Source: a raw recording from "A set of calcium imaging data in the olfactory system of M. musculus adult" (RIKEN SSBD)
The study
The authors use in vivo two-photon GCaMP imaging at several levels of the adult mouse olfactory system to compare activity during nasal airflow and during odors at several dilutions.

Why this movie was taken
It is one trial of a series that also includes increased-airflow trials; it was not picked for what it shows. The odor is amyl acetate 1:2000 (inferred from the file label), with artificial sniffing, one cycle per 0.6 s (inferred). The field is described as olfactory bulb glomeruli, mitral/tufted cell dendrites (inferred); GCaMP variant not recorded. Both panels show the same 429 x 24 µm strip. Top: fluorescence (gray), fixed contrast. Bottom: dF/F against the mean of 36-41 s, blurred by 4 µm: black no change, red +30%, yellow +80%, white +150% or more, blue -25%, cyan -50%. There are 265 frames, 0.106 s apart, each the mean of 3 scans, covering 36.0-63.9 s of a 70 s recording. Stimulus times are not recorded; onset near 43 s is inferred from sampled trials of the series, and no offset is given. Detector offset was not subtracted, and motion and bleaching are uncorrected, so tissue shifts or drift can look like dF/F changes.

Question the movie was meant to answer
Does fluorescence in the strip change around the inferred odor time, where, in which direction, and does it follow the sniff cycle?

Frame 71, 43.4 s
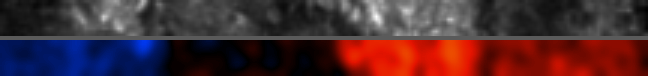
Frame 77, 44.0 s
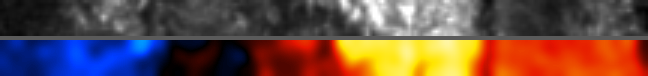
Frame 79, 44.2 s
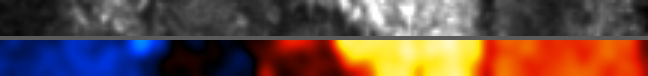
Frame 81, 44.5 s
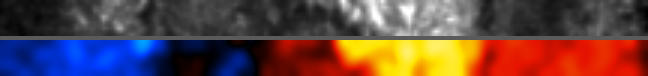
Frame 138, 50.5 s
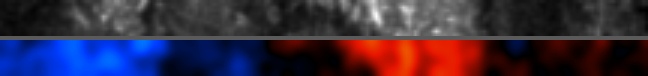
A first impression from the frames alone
Suppression holds, or slightly deepens, while the neighbouring excitation falls by more than half. Seen: the first territory goes negative by 43.4-44.0 s and stays about 20-28% below baseline until about 55.3 s. Its lowest troughs come late (48.7, 51.1, 54.3 s), although the second territory has fallen from about 100% to under 50%. Release comes only when the last excitatory pulse fails. Known: lateral or presynaptic inhibition would be expected to track the drive of an active glomerulus. Inference: the suppression may be all-or-none, saturated, driven by glomeruli outside the strip, or not synaptic at all, for example odor reducing spontaneous or airflow-driven firing of this territory's own receptor neurons. The last option would also explain the halved sniff ripple.

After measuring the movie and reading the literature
Odor dims one glomerulus steadily while neighbour's response fades
In one recording, about 12 seconds of a banana-like odor kept one patch of mouse olfactory bulb about a quarter dimmer than before, even though the excited patch nearby lost more than half of its response, so the dimming does not simply mirror that neighbour.

Everything here is one odor trial of one strip. The cause is untested: receptor input was not imaged, inhibition was not blocked, and no dilution series was available, so whether suppression scales with drive cannot be asked.

Seen: during inferred amyl acetate delivery the first territory dims as a block up to a sharp border near 110 µm. It reaches -21% within a second and stays at -24 to -25% from about 47 to 54.6 s, while the second territory falls from +84% to +31%. All 16 sniffs lie beyond 3 SD below baseline, and 14 of 14 sub-blocks keep at least 90% of their early suppression. Correlation with the neighbour is +0.82, opposite to inverse tracking; proportional tracking predicts -10% at the end. Linear dependence on the visible excited territories is therefore unlikely within this trial.

Two parts of the original wording weaken. 'Deepens' is 2-4 points, partly attributable to bleaching. Release is not strictly tied to the failed excitatory pulse: the sniff at 54.9 s had already eased to -20% while the neighbour was unchanged, although the main jump, at 55.34-55.66 s, does coincide with the missing pulse. The middle territory is also weakly suppressed, in 10 of 16 sniffs.

Processing could affect size, not sign or shape: the colour scale was estimated, frames average three scans, a 4 µm blur was applied, and detector offset was not subtracted. The grey panel gives a deeper -30 to -36%. Motion is at most 0.15 µm, fluorescence nearly recovers, and increased airflow brightens the same 14 of 14 blocks. Small axial shifts and haemodynamics are not strictly excluded.

The sniff ripple is the best clue. It drops to 45-49% in 15 of 15 cycles without a phase change, whereas uniform dimming would leave 76%, and it returns afterwards. Since extra airflow excites this territory, I favour odor reducing its sniff-driven excitatory input (about 45%). The nearest paper I opened, PMC8059884, found suppressed mitral/tufted calcium nearly always paired with suppressed glutamate. Inhibition from glomeruli outside the strip, or saturated inhibition, is nearly as plausible (33%), and a calcium floor could flatten a graded effect (14%). PMC11908152 shows that evidence on scaling is mixed.

What is left as new is small: a within-trial comparison with an adapting neighbour that I did not find in the passages read. The likely source, Iwata 2017 (inferred), was not readable and may plot this trial. Receptor-terminal or glutamate imaging of this glomerulus would decide.

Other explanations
(1) Inter-glomerular inhibition from glomeruli outside the strip, or saturated so T2's fall does not matter: about 33%. For: onset within a few frames of T2; PMC11908152 finds suppression correlated with excitation across concentrations and cites Economo 2016 (not opened), where excitation poorly predicted amount of suppression. Against: nothing in the strip sustains its drive, but the strip is only 24 µm tall.
(2) Calcium/signal floor flattening a graded effect, as main cause: about 14%; can combine with the others. For: plateau, and compressed ripple. Against: a 6% ripple persists and troughs reach -29.6%, so not fully clamped.
(3) Inhibition falling linearly with T2 or R: about 3%. Against: r = +0.82, T2 = 0 intercept -28%, r > 0 in 14 of 14 blocks. Haze proportional to T2 cannot make that intercept.
(4) Motion, focus, bleaching, haemodynamics or display processing: about 5%. Against: sharp border, abrupt onset and recovery, sub-pixel shifts, opposite sign with airflow, ripple falling more than mean. Not excluded: small axial shifts, haemodynamics.

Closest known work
NEAREST, PMC8059884 (opened): glutamate and calcium in mouse mitral/tufted glomeruli. Same: odor-evoked suppression; suppressed calcium nearly always with suppressed glutamate; receptor-level inhibition listed as a possible cause. Differs: 2-8 s odors; the passages read do not compare suppression with an adapting neighbour over time. Left as new: only that within-trial time-course comparison and the ripple loss, in one trial.
PMC11908152 (opened): mitral/tufted glomeruli, including isoamyl acetate; suppression and excitation correlated across concentrations. Differs: not within one odor pulse.
PMC13116878 (opened): glomerular basal activity partly driven by airflow-evoked receptor-neuron firing, allowing graded decreases to odor. Differs: no sniff-by-sniff suppression in passages read.
PMC7335155 (opened): receptor-neuron antagonism; inhibitory responses easier to detect in glomeruli than cell bodies. Differs: input side, mixtures.
PMC6597857 (opened): artificial inhalation; phasic suppression, uncommon, limited by baseline activity.
PMC7378796 (opened): sniff-locking; does not test this.
Inagaki 2020, Cell Rep (cited in PMC8059884): not found, not opened.

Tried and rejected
Amplitude from the grey panel: larger because of a different black level; used only as a check. First colour scale: large residuals, replaced in a check. Inverse T1-T2 covariance: found positive instead. Bleaching line: removes some deepening, not the plateau. Registration: no displacement large enough. 'Release only at the last failed pulse': narrowed, since one earlier sniff had begun to recover. Multiplicative dimming as cause of the ripple loss: predicts 76%, measured 45-49%. Searches did not return the source or receptor-inhibition paper; the Economo 2016 search was refused. PMC4585128 had no matching passage; PMC3610170 only general remarks on inhibition.

